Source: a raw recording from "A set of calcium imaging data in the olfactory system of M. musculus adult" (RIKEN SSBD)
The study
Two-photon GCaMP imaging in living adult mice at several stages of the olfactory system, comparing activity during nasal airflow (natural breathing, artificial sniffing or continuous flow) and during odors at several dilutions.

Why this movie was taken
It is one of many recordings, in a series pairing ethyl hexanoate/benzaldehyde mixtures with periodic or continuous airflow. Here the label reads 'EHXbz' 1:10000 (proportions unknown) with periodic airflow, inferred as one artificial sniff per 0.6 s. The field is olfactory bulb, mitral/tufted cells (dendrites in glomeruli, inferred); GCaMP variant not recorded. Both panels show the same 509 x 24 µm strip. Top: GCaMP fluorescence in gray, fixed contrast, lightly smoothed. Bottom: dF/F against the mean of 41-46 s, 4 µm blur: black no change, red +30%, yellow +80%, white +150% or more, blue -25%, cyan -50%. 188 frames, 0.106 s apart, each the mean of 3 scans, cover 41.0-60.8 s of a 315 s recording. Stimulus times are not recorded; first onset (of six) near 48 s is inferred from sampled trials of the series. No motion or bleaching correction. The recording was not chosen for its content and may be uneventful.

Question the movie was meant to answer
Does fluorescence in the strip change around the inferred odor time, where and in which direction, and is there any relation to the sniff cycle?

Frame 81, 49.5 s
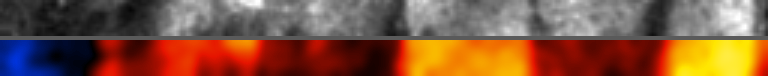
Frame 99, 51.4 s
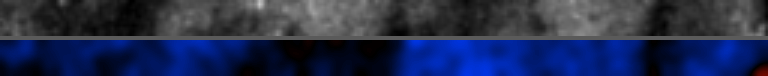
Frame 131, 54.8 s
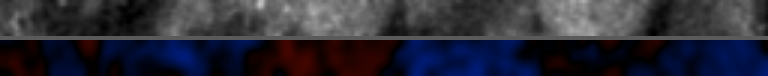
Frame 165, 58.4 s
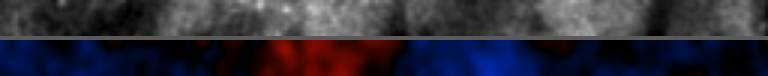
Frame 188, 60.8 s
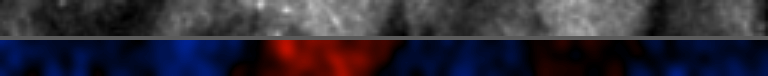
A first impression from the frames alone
After two odor waves the wide glomerulus falls below baseline and loses its sniff rhythm for over 2 s, while the near end keeps pulsing. Seen: calcium peaks about 94% above its mean, then sits 12-18% below it from about 50.5 s. The kymograph is nearly unmodulated until about 53 s, then the 0.6 s rhythm returns and the level is still about 6% low at the end. The low area keeps the sharp borders of the odor response and the near end keeps its full rhythm, so neither lost airflow nor general bleaching explains it. Known: GCaMP decay alone leaves signal above baseline, not below. Inference: recent odor drive switches off the airflow-driven input to this glomerulus, by sensory adaptation, presynaptic inhibition of the axons or lasting inhibition of mitral/tufted cells. The notes report a similar undershoot in a periodic-flow companion but only 3-4% in continuous flow, which suggests that the sniff-driven part of the baseline is what is lost. The dissociation between rhythm and resting level is the unusual part.

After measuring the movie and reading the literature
Brief odor temporarily silences one glomerulus's sniff rhythm
In two of two recordings with pulsed air through the nose of a living mouse, one smell-processing spot that had just responded strongly to about a second of odor nearly stopped following the air pulses for about two seconds and stayed dimmer than before for about ten, while a spot not excited by the odor kept pulsing.

First, what is missing: no sensory-axon imaging, no pharmacology, and one of six odor presentations per movie, in one field. The cause is therefore untested.

Air pulsed through the nose makes many glomeruli flicker with each sniff, even without odor. Here the wide glomerulus D flickers by about 17% peak to peak and the near end A by about 20%. Roughly a second of odor drives D to +100%. Afterwards D does not resume flickering: at 50.9-53.3 s its modulation is 4.4, at noise level, and its level is about 14.5% below baseline, while A keeps 95% of its rhythm. The loss fills the glomerulus with sharp borders, appears in the grey panel too, and is not phase jitter. Averaging three scans per frame blurs pulses equally before and after, so it cannot produce this. The first reader's observation stands.

It repeats in 1 of 1 other periodic movies (16% retained, level -17.6%). Near-complete loss is thus 2 of 2 events for D and 0 of 12 for other region-events. In 2 of 2 continuous-flow movies D is driven slightly harder but dips only 3-5%.

Is the low level separate from the lost rhythm? Partly. Pulses every 0.6 s that decay in 0.2-0.3 s pile up, so losing them lowers the mean. This predicts -9 to -13% in main against -14.7% observed, and -14 to -20% in the companion against -17.6%; over 14 region-events the drop follows the lost modulation (r = -0.88). But main D is lower than predicted in all four later windows and companion D in one of four. B, E and F dip beyond prediction in 6 of 6 early events, and B and E dip 6-8% under continuous flow, where no rhythm exists to lose. A second, slower component is needed; recovery of level takes about 8 s.

Stronger odor responses go with more rhythm loss (Spearman -0.78), but E in the companion peaks at 107% and keeps 85%, and B in main peaks at 93% and keeps 86%. Lateral inhibition from C is not needed, since D behaves alike whether C is active or not.

The likeliest cause of the rhythm loss is adaptation of D's sensory neurons, thought to use one pathway for odor and airflow (established knowledge, inferred here). Inhibition of their axons or of mitral/tufted cells remains possible.

Post-odor suppression of responding glomeruli is published (PMC13066794), as is habituation of peripheral origin (PMC4585128). What remains new is the brief loss of the airflow rhythm itself. The likely source paper could not be read and may plot these traces.

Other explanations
1. Presynaptic (GABA-B) inhibition of D's axons: for, local and lasting; against, usually shorter than an 8 s recovery (knowledge). About 20%, not separable here.
2. Postsynaptic inhibition or spike adaptation of mitral/tufted cells: for, post-odor suppression of responders is published (PMC13066794), main D falls below its pre-odor trough (-14.5 against -7.3), and B and E dip also under continuous flow; against, D itself dips little under continuous flow, though a lower floor there could hide it. About 25% for the rhythm loss; likely for the slower component.
3. Lateral inhibition from C, active after odor only in Conc_30 (+19%): D loses its rhythm equally in main, where C is near 0. Below 5%; other unseen neighbours are not tested.
4. Lingering odor keeping receptors adapted: possible, since C in Conc_30 keeps pulsing at +19% to the end; untested.
5. Odor strength alone sets the loss: for, retained rhythm falls with mean odor response over 14 region-events (Spearman -0.78) and with peak (-0.72); against, E in Conc_30 peaks at 107% and keeps 85% and B in main peaks at 93% and keeps 86%. Partly true.
6. Motion, bleaching, detector or stopped airflow: shifts are tiny, signals recover, A keeps 82-95% and E 75-85%. Below 3%.

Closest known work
Nearest: PMC13066794 (opened): mouse mitral/tufted glomeruli; responders are suppressed after odor offset, an inverted afterimage lasting seconds. Same: post-odor suppression of responders. Differs: 5 s odors, population vectors; passages read do not separate sniff rhythm from level or compare flow modes. What is left as new is the loss of the airflow rhythm in one glomerulus after about 1 s of odor and its dependence on flow mode.
PMC4585128 (opened): 30 s odor weakens later odor responses for minutes, attributed to sensory neurons. Differs: tests odor, not airflow, responses.
PMC8474650 (opened in part): output adapts more than input; cites substantial sensory-neuron recovery by 6 s. Supports the bulbar rival.
PMC7378796 (opened in part): sniff-locked calcium in axons and output cells; no post-odor loss in passages read.
PMC6597857 (opened in part): artificial inhalation; no matching result in passages read.
Connelly 2015 (PMC4299258): not in the open collection.

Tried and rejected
Rejected: lateral inhibition from C; stopped airflow, motion, bleaching, repeated frames; phase jitter (SD also falls). Narrowed: my earlier view that the dip is mostly one effect; later windows and B, E, F show an excess dip. Also withdrawn: that odor strength is no predictor; it predicts part. Conc_30 E lost more rhythm at 53.3-55.7 s (7.8) than just after odor (2.5), and main B likewise (7.8 against 2.5), so their single-window values are noisy. F's rhythm is too near noise to judge. Cross-movie brightness (D 15-24% dimmer under continuous flow, other regions off by up to 20%) is only weak support. The motion step crashed in a check and was rerun in a check.

